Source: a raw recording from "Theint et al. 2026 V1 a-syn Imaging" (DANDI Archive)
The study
Lewy body dementias involve alpha-synuclein aggregates in cortical neurons and impaired visual perception. Thy1-jRGECO1a mice were injected in primary visual cortex (V1) with alpha-synuclein pre-formed fibrils, which seed aggregates, or a control solution, and imaged awake through a cranial window over the following months.

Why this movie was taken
It is one of many recordings of spontaneous and visually evoked activity, not chosen for what it shows. Awake, head-fixed mouse 627, upper layers of V1, 4 months after injection; fibrils or control is not stated. jRGECO1a (red indicator, shown in grey) brightens in neurons and their processes when they fire; it does not report aggregates. Left: fluorescence. Right: same field, dF/F against each pixel's 30th percentile in the clip, black 0% to white +73%; faint flickering grain is photon noise. By protocol, gratings drifting in one of 8 directions were shown to the opposite eye for 1 s, with 3 s of gray between; onsets and directions are not in the file. Excerpt of 59.6 s, 150 frames, 0.4 s each (4 raw frames averaged, so fast events are blurred); 1.1 µm pixels. Frames were rigidly aligned; motion in depth and bleaching are uncorrected. Contrast is fixed within this movie; orientation may be rotated or mirrored.

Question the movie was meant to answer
Which neurons in this field change in fluorescence during grating presentation, when, and how strongly?

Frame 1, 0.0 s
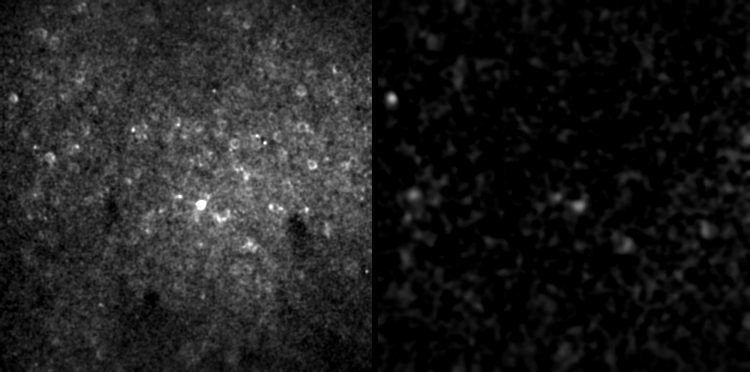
The imaged upper layer of visual cortex, probably layer 2/3, is mostly quiet at this moment, with a handful of neurons carrying raised calcium. Thy1 drives jRGECO1a mainly in excitatory pyramidal cells. Their somata appear as small rings because the indicator fills the cytoplasm and is largely kept out of the nucleus, while the haze between them is neuropil, the mesh of dendrites and axons. The unlabelled dark patches are probably blood vessels or their shadows. A few compact bright spots may be processes, or indicator trapped in lysosomes, which is known for jRGECO1a (PMC4846379) and for Thy1-jRGECO1a mice (PMC6181368), so resting brightness alone does not mean firing.

When a pyramidal cell spikes, voltage-gated channels admit calcium, and the indicator brightens within tens of milliseconds. It fades quickly too: in V1 of anaesthetised Thy1-jRGECO1a mice the half-decay was 0.11-0.18 s (PMC6181368), so a cell that stops firing can lose most of its signal between two frames here. In mouse V1, such cells typically fire sparsely and prefer particular grating orientations, so each stimulus should recruit a different small subset. Fibril-seeded aggregates could disturb that balance, but this animal's treatment is unknown.

In dF/F, the strongest activity is in one cell at the field's edge, with weaker rises in the bright central soma, a close neighbour and a few others. Because this is the first frame, these rises may be the tails of earlier firing, either evoked or spontaneous.

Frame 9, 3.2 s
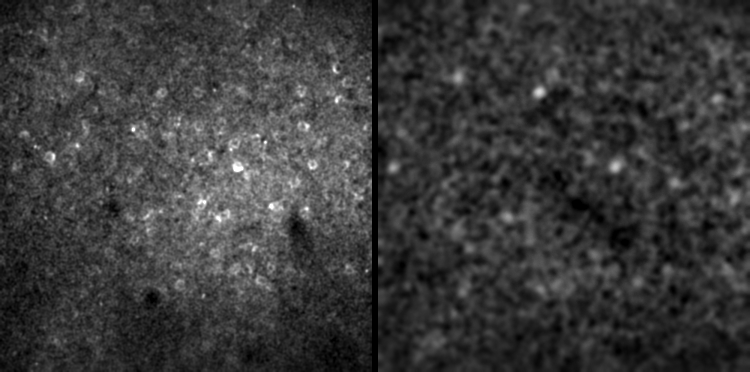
Layer 2/3 shifts from brief firing in scattered cells to a new active subset, accompanied by a diffuse rise across the field. The initially active cells fall nearly to baseline by 0.4 s, supporting the idea that they were tails of earlier firing. The central soma brightens again at 2.0 s with a small group of other cells, then dims by 2.8 s, so it had two separate calcium transients.

At 3.2 s, other neurons take over: a soma near the central one brightens sharply within one frame, as does a cell farther away, while the central soma is back to a dim ring. This turnover fits sparse, selective firing, though spontaneous firing would look similar.

The widespread rise between cells builds by 2.8 s and strengthens at 3.2 s. It probably reflects neuropil calcium from many dendrites and axons, driven by a grating or by arousal. The compact bright spots and the resting outlines of cells stay as they were, so movement in depth is an unlikely source.

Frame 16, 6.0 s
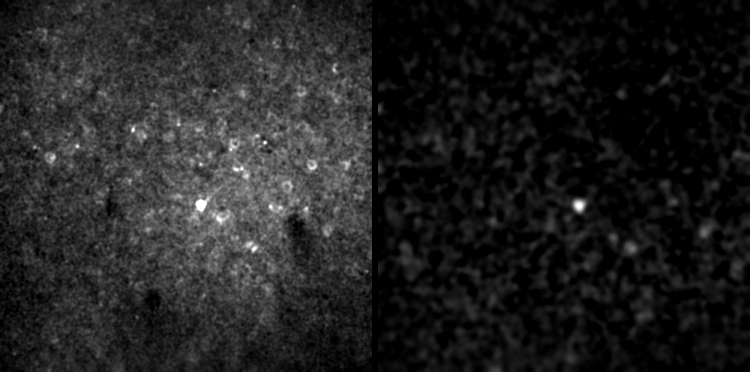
Layer 2/3 passes activity through a series of different neurons during a broad rise in calcium, then the field falls nearly silent. The cell near the centre that lit up at 3.2 s stays raised through 4.8 s. Meanwhile a distant soma peaks at 3.6 s and declines over the next second, and another cell peaks at 4.0 s; all three sink into the raised surround by 5.2 s. New cells take over at 4.8 and 5.2 s, as brief spike bursts and rapid calcium clearance would produce. A signal held for more than a second implies continued firing, since the indicator itself fades within a few tenths of a second.

The diffuse neuropil signal strengthens at 4.8-5.2 s, then collapses by 5.6 s. A grating offset or falling arousal could end shared input. So quick a drop needs no other cause, given the indicator's fast decay, and the fixed bright spots and cell outlines do not change with it.

Against that low background, the central soma brightens strongly at 6.0 s, to about 65% dF/F, from near baseline one frame earlier. Its isolated rise suggests its own burst of firing, coming just after the shared activity has ended.

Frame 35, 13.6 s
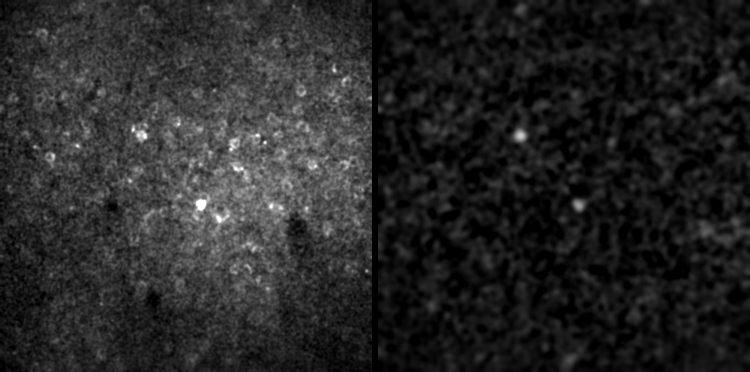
Layer 2/3 settles into a repeating cycle of activity, with small, changing sets of neurons in each round. The neuropil signal peaks at 5.2, 9.2 and 13.2 s, exactly 4.0 s apart, with smaller rises between and a deep low around 10.8 s. That interval equals the protocol's 1 s grating plus 3 s of gray, so the gratings probably drive it, although arousal or small movements locked to the screen could add to it.

The central soma follows the same interval, but late: after 2.0 and 6.0 s it rises weakly around 9.6-10.4 s, and is climbing again at 13.6 s, each time as the neuropil signal falls from its peak. It is a dim ring in between. A neuron that answers the end of a grating, or answers slowly, would do this; without onset times the two cannot be separated.

Most other cells are less regular. A soma near the central one is raised at 7.2-7.6 s and again from 12.4 to 13.2 s, but not at 9.6 s. Different neurons near the field's edge peak at 8.4, 9.6 and 11.6 s, and the first of them returns at 12.0 s. At 13.6 s a cell farther from the centre is active with the central soma. Such turnover from cycle to cycle is expected if successive directions drive differently tuned cells, though chance firing cannot be excluded.

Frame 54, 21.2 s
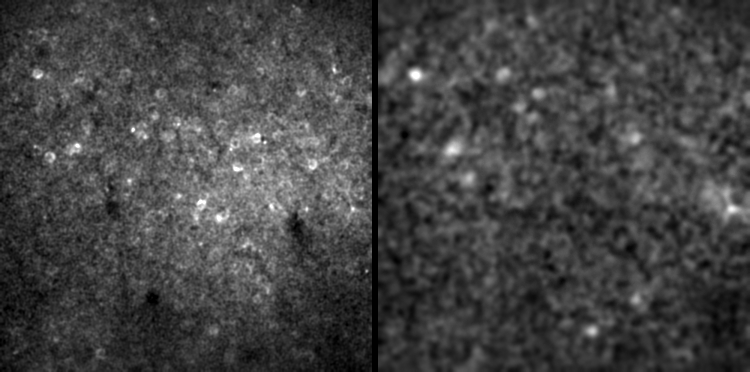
Layer 2/3 goes through two more rounds of its roughly 4 s cycle, each recruiting a different mixture of neurons. The central soma peaks at 14.0 s, and as it fades others take over: about half a dozen scattered somata are strong at 16.0 s and near baseline by 17.6 s. Two of them stay raised for more than a second, which implies continued spiking, since jRGECO1a fades much faster than that. At 21.2 s roughly ten cells rise together with a stronger neuropil signal, again four cycles after the 5.2 s peak. One soma appears in both groups but most do not, as expected if successive gratings drive differently tuned cells. At the field's edge, an active structure with fine extensions is probably a soma or dendrite with calcium spreading into its processes.

Between these groups the central soma fires again, rising at 17.6 s, peaking near 48% dF/F at 18.0-18.4 s and fading by 18.8 s. The whole field reaches its lowest level only at 19.2 s, when this soma is already back to a dim ring. A second soma toward the field's edge rises with it at both 14.0-14.4 and 18.0-18.4 s. Two separated cells sharing this late phase suggest a common response after the main activity, perhaps to grating offset.

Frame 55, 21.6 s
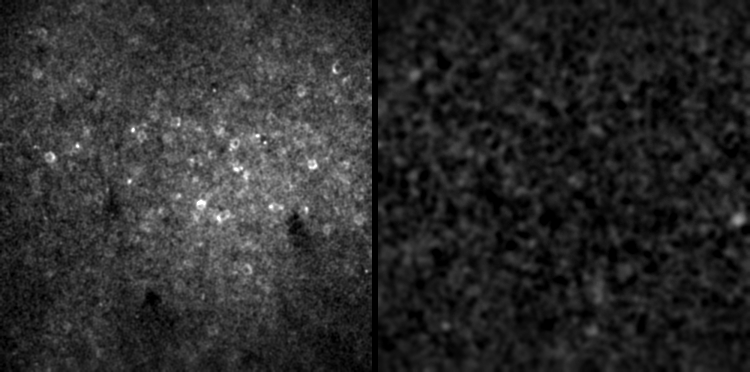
The layer 2/3 group that rose together at 21.2 s is nearly gone 0.4 s later, and the neuropil signal falls with it. Calcium extrusion and buffering can account for this. With a half-decay of 0.11-0.18 s measured in anaesthetised Thy1-jRGECO1a mice (PMC6181368), cells that stop firing together should lose about 80-90% of their signal in one such interval. A shared end of firing, as when a stimulus-driven volley stops, is therefore the simplest explanation.

The cells' appearance changes for the same reason: active somata shine as bright bodies, and without calcium they return to faint rings of resting indicator, sometimes with a compact bright spot beside them. The fixed spots, vessel shadows and resting rings keep their places and sharpness, so the tissue has probably not moved in depth.

The central soma holds a small signal, about 10% dF/F, through this collapse. At the field's edge, the branched structure is replaced by a rounded spot slightly displaced from it, perhaps a neighbouring soma becoming active.

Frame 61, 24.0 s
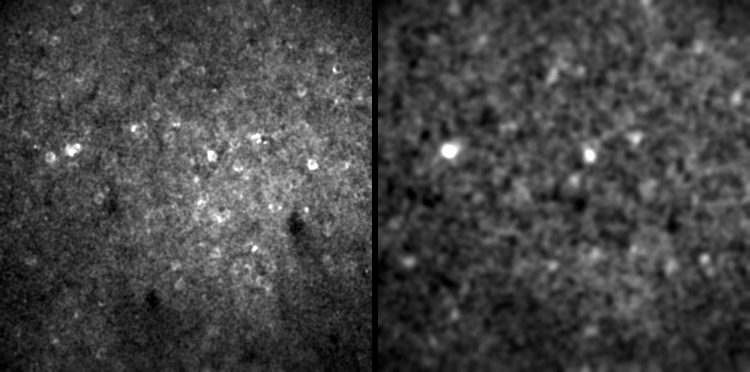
Layer 2/3 passes from a field-wide low into a new round of firing, led by two neurons. The signal between cells reaches its lowest level around 22.4-22.8 s, then climbs over 23.2-24.0 s. Several scattered somata rise at 23.2 s, and some fade within a frame or two. A soma near the centre then brightens sharply at 23.6 s, and is still strong at 24.0 s. A distant neuron, already clearly raised at 23.6 s, reaches the top of the scale at 24.0 s. These staggered rises in separate cells suggest individual spike bursts.

Before this, the central soma climbs from 22.0 s to about 50% dF/F at 22.4 s and is nearly back to baseline by 22.8 s, while the surround stays low. It last peaked at 18.0-18.4 s, so it again keeps the interval of about 4 s, and again fires after the shared activity of 21.2 s has ended. Its rise and fall in place fit a burst of its own.

The neuropil recovery probably reflects renewed synaptic drive, from a grating or arousal, as the next cycle begins.

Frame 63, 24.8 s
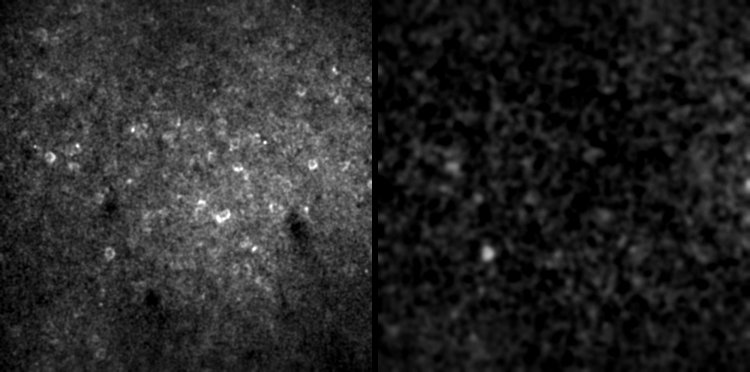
Layer 2/3 drops back to a low state within 0.8 s, leaving only a few neurons with raised calcium. The neuropil signal falls sharply by 24.4 s and further by 24.8 s. The near-centre soma that led the last round loses most of its signal by 24.4 s, while the distant one stays strong at 24.4 s and falls by 24.8 s. Because each cell fades on its own schedule, the end of its firing followed by calcium clearance explains the loss, and jRGECO1a is fast enough to follow it. The compact spots left beside the distant cell are present throughout and are probably not calcium signals.

The central soma is at its own baseline in both frames, visible only as resting indicator.

A different soma lights up at 24.4 s and holds near 50% dF/F through 24.8 s as the surround darkens, and a cell at the field's edge peaks at 24.4 s. These are probably new bursts. The first cell is invisible at 24.0 s, as many dimly labelled cells are until they fire.

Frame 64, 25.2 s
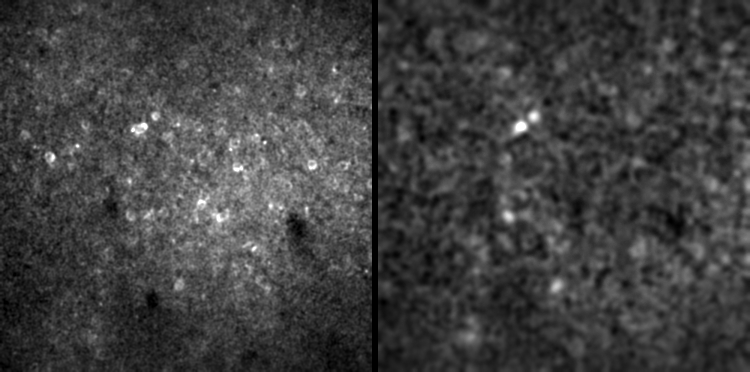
Layer 2/3 leaves the low state with a different set of active neurons, led by two adjacent somata that go from near baseline to strong calcium signals within 0.4 s. Both reach well over 60% dF/F, and the brighter hits the top of the scale. Its faint ring was already visible at 24.8 s, and its neighbour, too dim to outline at rest, appears beside it as it fires. Two other scattered somata rise more weakly. Neighbouring cells in mouse V1 often differ in orientation preference, so their joint rise could come from shared input, a grating, or chance.

Neuropil signal surges across the field at the same time, almost to its 24.0 s level. The timing, 4.0 s after the 21.2 s peak, fits the grating cycle, so a new volley of visual input probably drives both the neuropil and the cells. The soma that held through 24.8 s fades to the level of this raised surround, which calcium clearance in one frame can explain. The central soma stays close to baseline.

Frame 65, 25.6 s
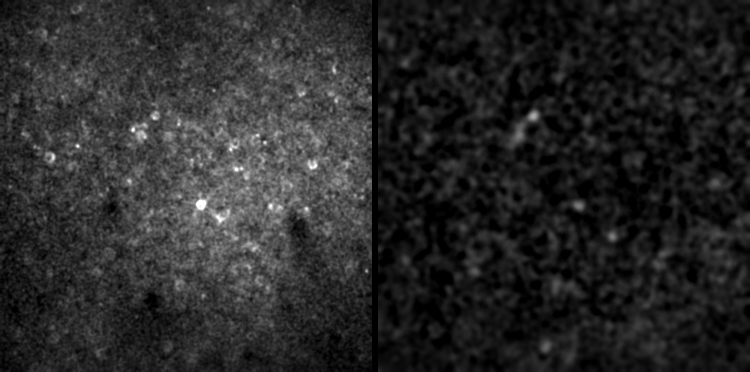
Layer 2/3 falls back into the low state within 0.4 s. The two adjacent somata that led the last rise part ways: the brighter one drops from the top of the scale to about 24% dF/F and shows again as a faint ring beside a compact, constant spot, while its neighbour dims only to about 41%. A full stop in one cell and a few further spikes in the other would give this difference, since jRGECO1a loses most of its signal in one frame once firing ends.

The neuropil signal drops across the field at the same time, and the two other raised somata fade, as expected when a shared drive ends. Meanwhile the central soma lights up as a bright, filled body, reaching about 30% dF/F from 5% one frame before. It is active just as the others fall silent, as in earlier rounds, so a burst of its own late in the cycle is the likeliest reading. A few weak new rises elsewhere are too small to assign.

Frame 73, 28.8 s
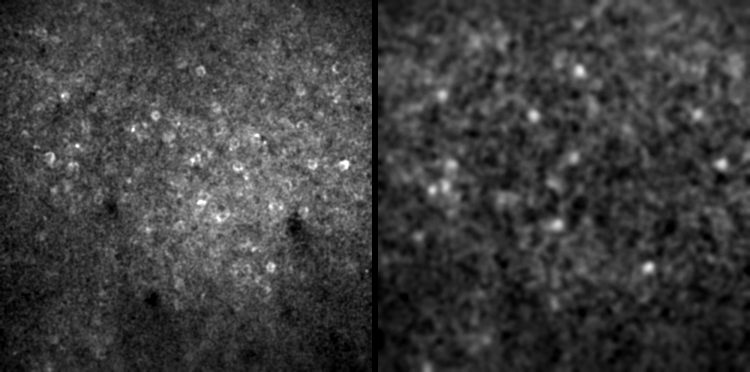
Layer 2/3 passes through another deep low, in which the central soma completes its burst, then recruits ten or more scattered somata as neuropil signal recovers. The central soma climbs from 26.0 s to a peak near 59% dF/F at 26.4 s and is almost back to baseline by 26.8 s, while the surround stays dark. It peaked at 22.4 s before, so it keeps its 4 s interval.

The surround is darkest from 26.0 to 27.2 s and climbs through 28.8 s, a rise that would fit returning synaptic drive from the next grating, with any change in arousal added. At the field's edge, a soma is faint at 27.6 s, bright at 28.4 s and brighter at 28.8 s, a good candidate for a real burst that builds over more than one frame. Most others appear only at 28.8 s, close to the time in the cycle at which earlier groups rose.

The adjacent pair fires at different times: one is raised again from 27.2 to 28.0 s, while its neighbour stays silent until 28.8 s. They are probably two neurons with partly separate input, despite their joint start at 25.2 s.

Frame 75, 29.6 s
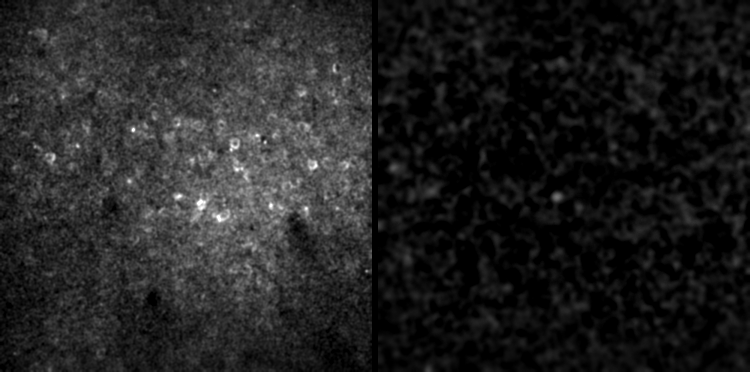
Layer 2/3 loses its latest active group in two steps and returns to the low state by 29.6 s. Many of the raised somata fade at 29.2 s while neuropil signal falls only moderately and a few new cells rise; then almost everything drops together. The edge soma that built up to 28.8 s dims in place over both steps, from about 55 to 36 and then 8% dF/F. This decline is slower than the indicator's own decay, so its firing probably tapered off before stopping. The final joint loss fits the end of a shared drive, with fast calcium clearance.

A soma that brightens only at 29.2 s and is gone at 29.6 s needs no more than a single brief burst. The central soma is near 12% dF/F, with resting indicator making it stand out.

The clearest remaining signal is a compact spot beside the central soma, raised to about 26% at 29.6 s. It also rose at 21.2 and 26.8 s in the same place, so it is probably a small soma or process that fires repeatedly.

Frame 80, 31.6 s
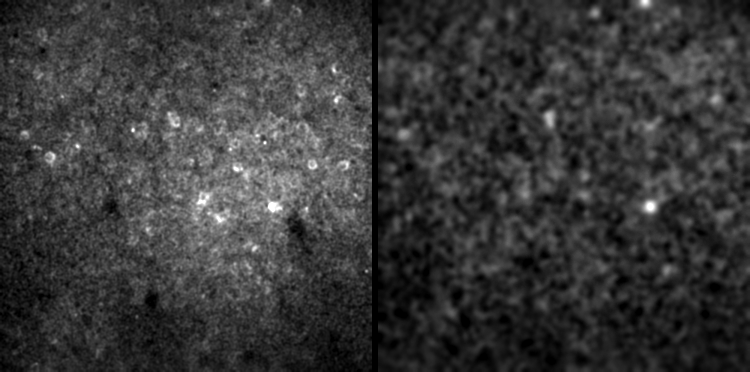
Layer 2/3 sinks into another deep low, hands activity between small sets of cells, then regains neuropil signal with one strongly active neuron. While the surround is darkest, at 30.0-30.4 s, the central soma stands out as a filled, bright body at about 44% dF/F in both frames, then falls to 9% at 30.8 s. It is again 4 s after its last burst, which favours stimulus-linked firing in this cell, late in the cycle. The spot beside it is back at baseline by 30.0 s, a brief burst that has cleared.

Several scattered somata rise at 30.8 s and are mostly lost by 31.2 s, as expected for short bursts read by a fast indicator.

Neuropil then builds through 31.6 s, when a soma beside the vessel-like shadow brightens sharply. It was already visible at 31.2 s with little dF/F rise, so a spike burst is the likely cause. Shared input, perhaps from the next grating, could drive both.

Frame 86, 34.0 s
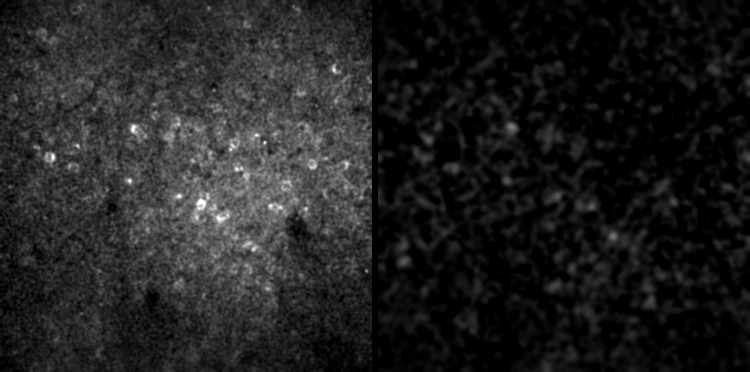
Layer 2/3 hands firing through several scattered neurons while neuropil calcium stays raised, then drops abruptly into another deep low. The soma beside the vessel-like shadow fades in place, from about 71% dF/F at 31.6 s to 57 and 35% at 32.0 and 32.4 s. This is slower than the indicator's own decay, so its firing probably waned over about a second. A cell at the field's edge rises at 32.0 s, peaks at 32.4 s and falls by half at 32.8 s.

At 32.8 s, four separate somata are strong together, one of them already raised at 32.4 s. The strongest stays at the top of the scale for three frames, through 33.6 s, while a ring-shaped neighbour hardly changes, making it one of the better candidates for sustained firing. A second lasts through 33.2 s; the other two decline by then. This peak again falls 4 s after the last large group, so a shared grating response is likely, although onset times are missing.

Neuropil weakens at 33.6 s and collapses at 34.0 s, when the sustained cell drops to about 17% and shows as a faint ring. That one-step loss fits the end of firing. The central soma is close to baseline, near 9%.

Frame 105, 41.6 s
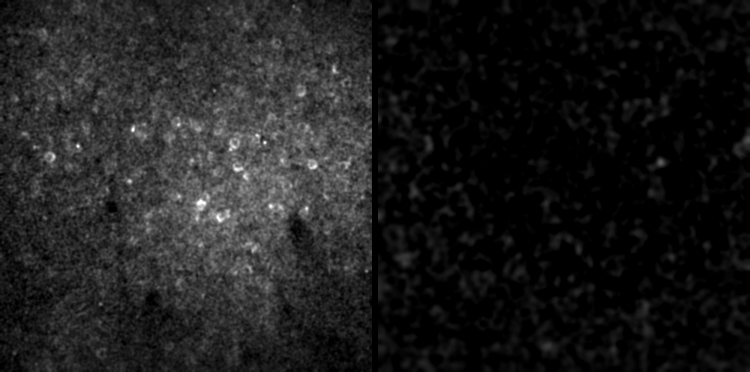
Layer 2/3 goes through two rounds of scattered activity, with the central soma firing before and between them, and ends almost silent. The central soma rises to about 29% dF/F at 34.4 s and far more strongly, 63%, at 38.4 s. Both bursts come while the surround is low, and 4.0 s apart.

The first round starts at 35.2 s with one bright soma beside a weaker patch, perhaps a neighbour or process. It builds as others reach the top of the scale, one at 35.6 s and a soma near the centre at 36.0 s. It is widest at 36.8-37.2 s, with more than a dozen raised cells, including one partly overlapping the central soma. Almost all are lost by 38.0 s.

The second round, at 39.2 s, has about ten separate somata, led by two adjacent cells. Nearly all fade by 40.4 s although neuropil signal stays up, so these cells stopped firing while other input continued. Neuropil may therefore include dendrites and axons of cells that are not firing here.

Neuropil then collapses by 41.6 s. Several rings and the central soma remain visible with little dF/F rise, showing resting indicator and not firing. The regular spacing suggests that the gratings pace these rounds.

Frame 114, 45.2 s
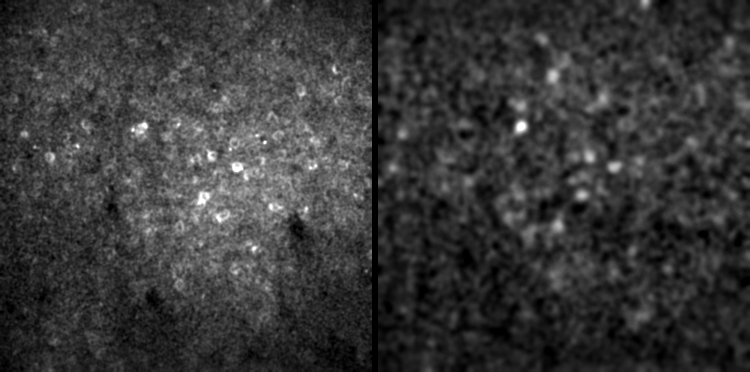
Layer 2/3 is quiet apart from one short burst of the central soma, then recruits neurons one after another as neuropil calcium returns. The central soma rises to about 40% dF/F at 42.0 s, in a dark surround, and is down to about 9% at 42.4 s, when its body still looks bright. This burst too comes about 4 s after the last one. At 42.4 s almost no other cell exceeds baseline, although many somata stand out as rings of resting indicator.

A soma near the centre leads the recovery: it is a plain ring through 43.2 s, bright by 44.0 s and still raised at 44.8 and 45.2 s. More than a second of raised calcium, with so fast an indicator, implies repeated firing. An edge soma, faintly raised at 43.2 s, peaks at 44.4-44.8 s and declines by 45.2 s.

At 45.2 s another soma, moderately raised one frame before, becomes the brightest, and several others rise, including one overlapping the central soma, which itself stays near baseline. The staggered onsets favour real firing, and the broad peak again keeps the 4 s interval, so it is probably driven by gratings.

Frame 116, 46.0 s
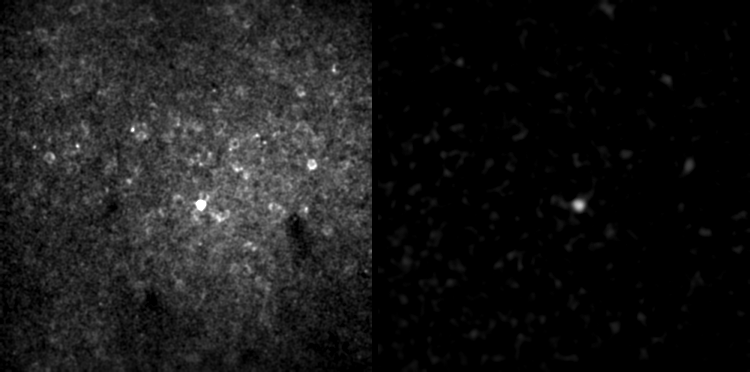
Layer 2/3 loses its latest active group within 0.4 s and sinks into another low state, in which the central soma alone lights up strongly. Neuropil signal and nearly all raised somata drop together at 45.6 s. The brightest cell of 45.2 s falls from the top of the scale to about 26% dF/F, then to a faint ring with a constant compact spot beside it. A joint loss this fast fits the end of shared drive, because jRGECO1a in these mice can lose most of its signal within one frame.

The central soma is still a ring with a weak rise, about 16%, at 45.6 s, then a filled, very bright body at 50% at 46.0 s. Its previous burst was at 42.0 s, so it again fires about 4 s later and just after the wider activity has ended. A spike burst is the likeliest cause. Faint extensions around it could be proximal dendrites sharing the calcium rise. A distant soma shows as a bright ring with only a weak rise, mostly resting indicator.

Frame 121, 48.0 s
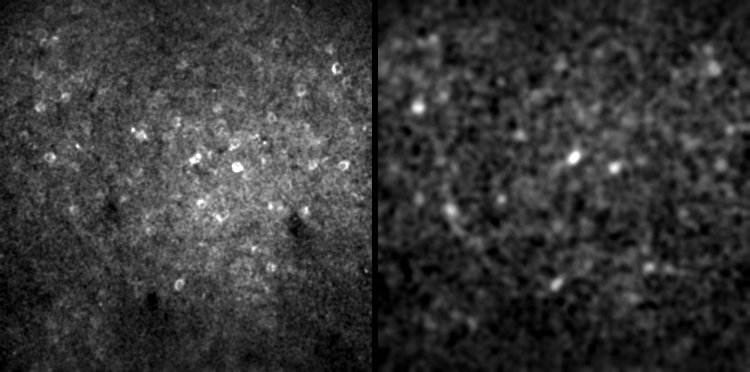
Layer 2/3 moves from a low state in which only the central soma is active to a broad neuropil rise and then a new set of cells. The central soma is stronger still at 46.4 s, about 60% dF/F, then falls to about 13% by 46.8 s while the surround stays dark and its body remains in view. That supports a real burst followed by calcium clearance. A stubby patch beside it is weakly raised at 46.4 s. The same patch was much brighter at 18.0 s, so it is probably a neighbouring cell or process that sometimes fires with this soma.

Neuropil signal returns across the field at 47.2 s, as at the start of earlier rounds. One soma brightens sharply then and loses about half of its signal by 47.6 s.

At 48.0 s several scattered somata rise, led by two near the centre and one near the field's edge. The weaker of the central two was already outlined and slightly raised at 47.6 s. The stronger had no clear outline until it fired, which is common among dimly labelled cells. Both rises fit spike bursts at the usual point in the cycle.

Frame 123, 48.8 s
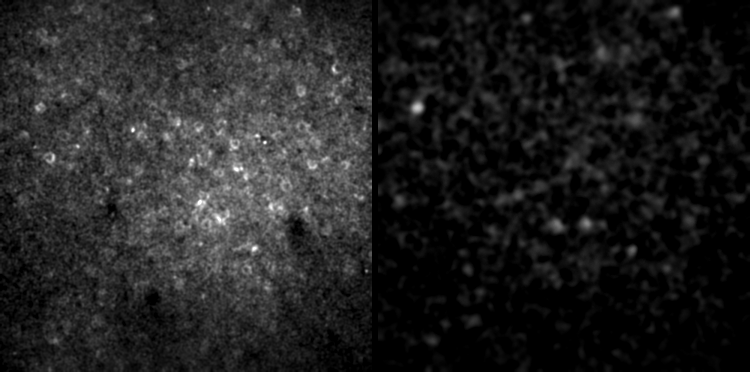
Layer 2/3 loses most of its latest active group before the neuropil signal falls, while one neuron near the field's edge keeps its calcium high. That cell is strong at 48.0 s, strongest at 48.4 s and still near 49% dF/F at 48.8 s, when almost everything around it has dimmed. Its ring stays recognisable throughout. Because the indicator fades within a few tenths of a second, this persistence means continued spiking, whether evoked or spontaneous.

The two leading cells near the centre drop towards the level of the surround by 48.4 s while neuropil signal remains up. These cells stopped firing before the shared input ended, so neuropil does not simply mirror their spikes. Two other somata rise at 48.4 s and mostly fade by 48.8 s.

The neuropil then collapses within one frame, which a fast indicator allows once shared drive ends. The central soma is at baseline, its resting indicator broken into small bright parts, so it has not yet begun the late burst seen in earlier cycles. A weakly raised pair of somata nearby is probably firing.

